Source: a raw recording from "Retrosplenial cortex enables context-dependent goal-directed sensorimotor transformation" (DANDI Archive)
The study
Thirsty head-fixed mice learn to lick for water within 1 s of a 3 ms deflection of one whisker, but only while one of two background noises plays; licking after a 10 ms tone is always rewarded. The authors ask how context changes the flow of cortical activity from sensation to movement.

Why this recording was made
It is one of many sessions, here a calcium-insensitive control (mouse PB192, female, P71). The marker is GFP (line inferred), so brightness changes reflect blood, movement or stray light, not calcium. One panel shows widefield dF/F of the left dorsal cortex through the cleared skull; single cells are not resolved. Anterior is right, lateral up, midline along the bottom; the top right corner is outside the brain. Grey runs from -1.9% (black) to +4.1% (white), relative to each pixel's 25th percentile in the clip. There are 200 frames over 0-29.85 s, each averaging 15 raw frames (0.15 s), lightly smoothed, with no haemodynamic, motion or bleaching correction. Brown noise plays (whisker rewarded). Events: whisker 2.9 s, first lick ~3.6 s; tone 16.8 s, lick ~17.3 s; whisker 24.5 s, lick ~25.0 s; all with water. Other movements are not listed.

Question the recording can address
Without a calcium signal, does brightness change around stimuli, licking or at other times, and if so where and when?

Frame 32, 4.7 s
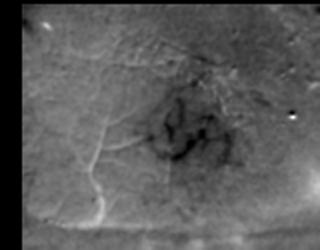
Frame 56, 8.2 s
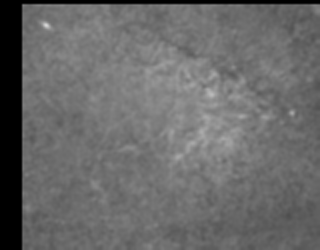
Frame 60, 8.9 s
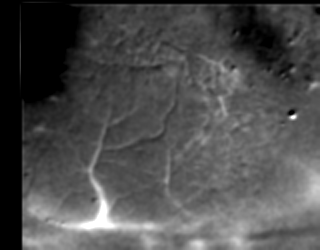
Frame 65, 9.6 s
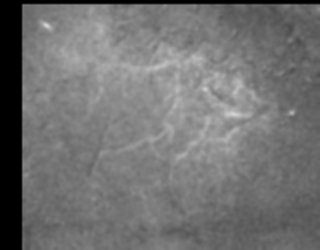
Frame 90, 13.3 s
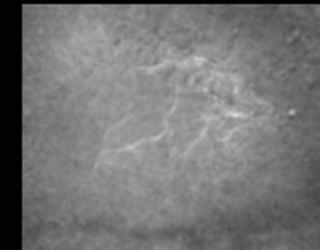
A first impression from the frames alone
A probable venous phase follows arterial filling, and a vessel treated as part of the main artery may be a vein. Seen: during movement (4.1, 17.9, 25.5 s) the curved vessel brightens together with the posterior vein and visibly joins it. At 4.7 s its posterior stretch is still bright while the crooked central network is dark. By 5.1-5.8 s a stretch along the same course is dark, and at 6.8 s it is the most distinct dark line left inside a blurred patch. A long anterolateral vessel is also dark at 6.8-8.2 s, and is bright at 8.9 and 25.1 s. Inference: blood passes from arteries to tissue to draining veins over about 2 s, with a volume or oxygenation change in the veins last. This weakens the reading of 13.8 s in the notes, because the 'posteromedial arterial stretch' that stayed bright lies on this course and may be venous, so it may not show dilation spreading from lateral to medial. An artery running beside the vein is the main alternative.

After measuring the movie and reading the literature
Late dark vessel mostly an artery beside vein
In one mouse, a vessel that seemed to brighten with the veins and then darken late is, in its posterior part, most likely two vessels side by side, a vein that looks paler during movement and an artery that darkens afterwards, so the recording does not establish blood passing from arteries into veins.

No test here can prove which vessel is an artery: that needs flow, angiography or two-colour reflectance. Vessel names below are inferred from shape, connection and behaviour.

The reader saw one vessel brighten with the posterior vein during licking and then turn dark last, and inferred blood moving from arteries to veins. The appearance is real: the line joins the posterior vein in 3 of 3 bouts, and a dark line on nearly the same course stands out at 6.8 s. The inference requires the bright and dark lines to be one vessel. In the posterior stretch they are not. In 6 of 6 bouts, from one mouse in two sessions, the early dark line lies at +3 to +5 pixels and the lick-bright line at -0.1 to -0.7. In low-motion frames the first follows the crooked network and opposes the posterior vein; the second does the reverse. One frame shows both side by side. Motion adds edge contrast to the horizontal stretch, but large vertical veins hardly shift.

The simplest account is an artery beside a vein, the alternative the reader named. The artery darkens with its branches and recovers later than them in bouts 1 and 2, not consistently in bout 3. The vein appears to lose blood during movement, as published for draining veins at locomotion onset (PMC11931294).

Several measurements go the other way. The anterior stretch, the sharpest part of the 6.8 s line, is unresolved in the main movie's first bout, and its vein position darkens too. In that bout the posterior dark centre drifts toward the vein between 6.3 and 8.25 s, even without movement frames, but at under 0.1%. The other five bouts show no such drift. The posterior vein line falls below its reference in 2 of 6 bouts by about 0.14%, without a clear delay. A small venous contribution therefore remains possible, but a repeatable venous phase is not shown. The anterolateral vessel is clearly dark after 1 of 3 bouts.

Clipping hides exact minima near 5-6.4 and 19-20 s. Averaging and smoothing can merge two close vessels into one, which may be how the single-vessel impression arose.

The line still bright at 13.8 s lies at +3 to +4 pixels, the artery position, so this finding does not undermine that earlier reading.

The source paper uses these mice as controls and, in passages searched, reports no such sequence. What remains is a caution: paired vessels can mimic one vessel changing sign.

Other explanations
1. One vein, bright then dark last (the reader's reading). For: shared course; drift in main bout 1. Against: separate lines in 6 of 6 bouts; no fitted vein minimum clearly later than the artery in the main movie, and none repeatable across sessions. About 5%.
2. A weak venous darkening added to the artery's recovery. For: posterior vein line below reference in 2 of 6 bouts; low anterior vein fit in 3 of 6; drift survives removal of movement frames. Against: about 0.1% dF/F (session quiet SD 0.11-0.12), not clearly late, drift in 1 of 6; main bout 1 lacks a quiet pre-bout reference. About 20%, compatible with the best explanation.
3. One vessel displaced by movement. For: the near-horizontal stretch has a dark flank during licks. Against: the near-vertical stretch separates by about 3.5 px while posterior and second veins stay within 0.4 px during licks and show little contrast at rest (0.03, 0.01); both lines coexist in one frame. About 7%.
4. Display processing. Clipping removes exact minima, the 25th-percentile baseline sets the sign relative to each pixel's usual state, and 0.15 s averaging with smoothing blends the pair. Blending can make two vessels look like one; none of these alone gives two offset lines with opposite time courses. About 3%.

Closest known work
Nearest, opened: PMC11931294. Awake mice, 2343 locomotion events; draining veins lose haemoglobin at locomotion onset before arteries gain it; haemoglobin peaks at 3.13 s (artery), 3.19 s (whisker vein), 3.22 s (draining vein). Same: veins with apparently less blood during movement, arterial filling after. Differs: locomotion, haemoglobin measured, ROI averages; veins there did later rise above baseline. Left as new: only the identification of this pair in this mouse.
Opened: PMC12119086, GFP brightness altered by vessels, two-photon and widefield; no paired artery/vein separation in passages read. PMC7481125, retrograde arterial dilation about 1.15 mm/s in awake mice; no vein sequence in passages read.
Abstract only: PMC7556878, locomotion dilates cortical arteries; PMC4181491, most dural vessels constrict.

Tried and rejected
Main-movie paths on the second session: that session is shifted by about 10 px, so those numbers are discarded and paths were retraced. Two-profile fits: good fit (R2 0.97-0.98) but anterior regressors overlap (r 0.33-0.64), so anterior venous amplitudes carry little weight. Lag correlations for the vein component peak at 0.3-1.8 s with r 0.14-0.52; taken alone these favour a delay, but they are weak, several sit at the edge of the lag range, and movement frames were included. A check reran the comparison without movement frames. A check failed partway.

